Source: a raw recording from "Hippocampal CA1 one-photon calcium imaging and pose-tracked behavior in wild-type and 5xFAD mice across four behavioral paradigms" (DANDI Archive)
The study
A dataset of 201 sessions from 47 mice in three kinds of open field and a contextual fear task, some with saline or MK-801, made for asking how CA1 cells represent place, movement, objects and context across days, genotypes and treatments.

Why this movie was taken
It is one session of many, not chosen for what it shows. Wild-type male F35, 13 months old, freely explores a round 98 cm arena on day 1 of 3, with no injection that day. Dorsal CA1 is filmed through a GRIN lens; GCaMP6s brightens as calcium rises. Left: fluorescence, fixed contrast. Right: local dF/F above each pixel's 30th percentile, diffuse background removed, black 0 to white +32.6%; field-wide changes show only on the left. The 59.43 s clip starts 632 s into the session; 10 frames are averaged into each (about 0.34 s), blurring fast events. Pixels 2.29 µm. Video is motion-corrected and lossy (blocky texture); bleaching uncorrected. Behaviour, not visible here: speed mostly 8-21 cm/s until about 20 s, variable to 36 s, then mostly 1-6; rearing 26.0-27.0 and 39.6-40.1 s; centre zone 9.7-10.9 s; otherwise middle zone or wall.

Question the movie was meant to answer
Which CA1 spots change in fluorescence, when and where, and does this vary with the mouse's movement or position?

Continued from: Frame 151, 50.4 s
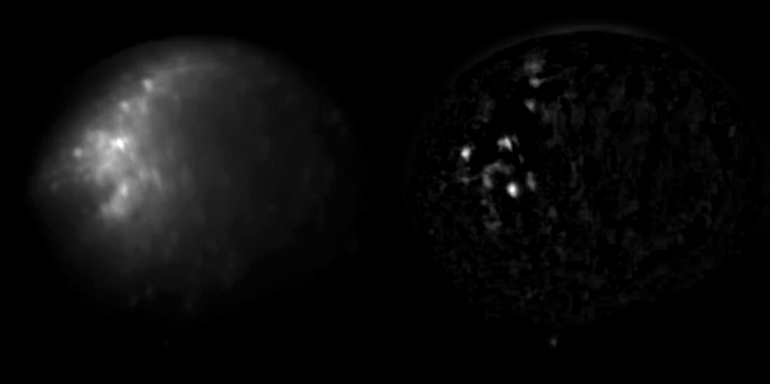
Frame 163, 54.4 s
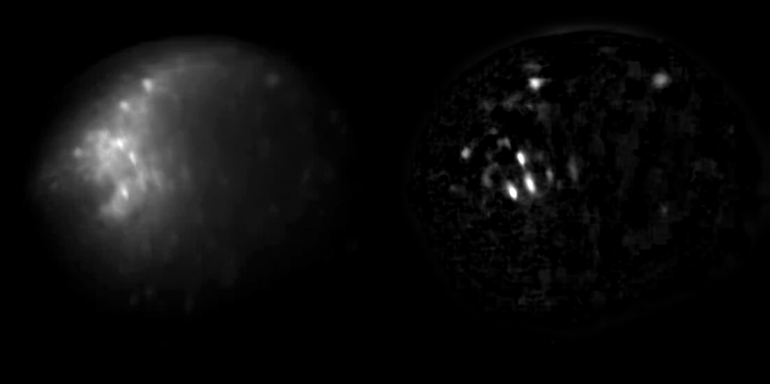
Several CA1 cells below the main group become active within about 1.5 s, after a lull, and most of them have fired before. The first burster drains until about 52.4 s, then turns from round to elongated and brightens again, so it has either refired or been joined by an overlapping neighbour. The elongated source above it, appearing at 53.1 s, lies on the one that joined the tapered source near 40.6 s. The inner-side source revives at 53.7 s, its third activation. By 54.4 s all three are very bright, two with clear raw spots, probably from repeated spikes.

Two weaker sources farther inward rise between 51.7 and 53.7 s, then dim as the trio peaks. The group's outer-edge cell and the wedge also fade, which favours cell-specific firing over refocusing.

An upper cell recovers from 53.7 s, and a source across the field, about 50 µm from the one active near 41 s, jumps up between 53.7 and 54.4 s with a raw counterpart; its soft outline suggests an out-of-focus soma. Shared excitation is possible, but such a cluster of onsets could be chance. Mean speed is about 6 cm/s from 52 to 54 s, after 2 cm/s, so the mouse was probably stepping forward rather than still. In other work, CA1 ensembles synchronize outside ripples, locked to theta, during both locomotion and immobility (PMC12517686); nothing here measures either rhythm.

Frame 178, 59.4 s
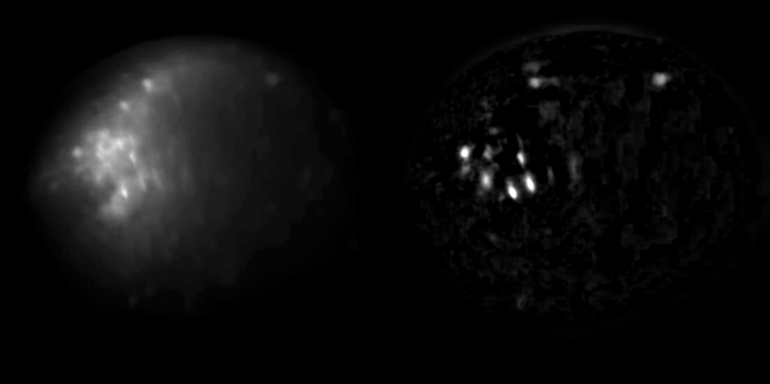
The lower two CA1 cells of the trio keep gaining calcium for about two seconds and then begin to clear it, while the third declines almost from its onset, so their near-joint rise has given way to separate courses. The lower two look steadily bright in dF/F, but raw fluorescence shows both reaching a maximum near 56.7 s; the inner one loses about 30% by 59.4 s and the other declines later and less. A single sharp-wave ripple lasts only about a tenth of a second in other work, so it would not readily explain such slow loading; repeated spiking is more likely. The third cell shrinks from about 56 s as a faint tail, perhaps its dendrite or a neighbour, appears above it.

Where the broad arc had been, a compact source grows from 55.1 s, peaks near 56.1 s and then dims slowly. It lies within about 10 µm of the earlier second burster, so this is probably that cell again, with the arc holding other cells. The outer-edge cell, weak until 58.4 s, is bright by 59.4 s with a matching raw spot, probably from a new burst, its third active episode here.

Patchy signal across the main group from 57.1 s accompanies dimming of the whole field as mean speed falls to 1-2 cm/s, so it may be neuropil or an optical change. Activity clearly persists in individual cells of the slow mouse; place tuning remains unresolved.

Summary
CA1 pyramidal cells integrate CA3 and entorhinal input under local inhibition. In other work they fire sparsely, often in place-field bursts; GCaMP6s reports the resulting calcium rise and outlasts the spikes.

Here a small, changing set of sources was active, mostly in or beside the brightest tissue. During running, activity passed from the main group (0 s) to elongated cells below it (7.7-10.1 s), then to the trio and lower pair (13.4-16.1 s), and to an outer cell that peaked near 18 s and drained over many seconds. A lower cell began a large transient at the first rear (26.2-26.9 s); a neighbour joined by 28.9 s, and both drained by 35.6 s. As the mouse slowed, upper cells, the wedge and lower sources kept changing (33-42 s). Later, two cells burst in sequence (43-45.7 s), activity declined (about 50 s), and three cells lit up within 1.5 s (53-54.4 s), then diverged. Several sites were active repeatedly: the outer cell (17, 49.6 and 59 s), an inner cell (37, 47 and 54 s) and both sequential bursters (43-45, then 53-55 s). Separately, diffuse fluorescence rose and fell across the whole field.

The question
The movie answers this partly. It shows where and when spots change: mostly in the bright patch and its lower and upper borders, with occasional distant sources.

Movement has two different answers. The diffuse raw fluorescence follows it: in two-second averages, the dimmer tissue correlates with speed at r = 0.82 (0.56 once the slow trend is removed), with a sharp fall as the mouse slowed (22.8-24.8 s) and recovery around the rear. The same comparison was positive in five other sessions, clearly in three and weakly in two (0.72, 0.64, 0.89, 0.40, 0.15). The local sources do not: neither the area of bright signal (r = -0.11) nor the number of onsets (r = 0.09) followed speed here. The first rear and the centre visit (9.7-10.9 s) are single coincidences, and the cell bright at the second rear began rising before it. Place tuning is not answered; it needs repeated passes and aligned trajectories.

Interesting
1. Diffuse fluorescence tracks running while the source count does not. It may report neuropil or out-of-focus calcium, but blood volume, depth motion and glial expression under CAG could contribute. Cells shift sideways by less than 1 µm, so lateral motion is not enough. Confidence in the correlation is moderate, in its cause low. A calcium-insensitive reference channel would test it.

2. Sources fade slowly, with half-times of about 2 to 9 s even where dF/F clipping makes them look flat. Repeated spiking is likely; a heavy calcium load or baseline drift could add. Confidence is moderate. Simultaneous electrophysiology could separate these. Slow, plateau-like CA1 calcium waves have followed viral GCaMP expression in other work (PMC11265795), but those travel across 200-300 µm patches and no such travelling front is evident here.

3. Clusters of onsets (about 26 and 53.5 s) look like shared drive, but the densest held six onsets in 1.3 s, no more than expected when each trace is shifted in time at random, and sources 40-80 µm apart were barely correlated. Synchrony is therefore not shown. Confidence that it is absent is low, because one minute gives few events. Full-rate onset times over the session, with hippocampal field recordings, could test it.

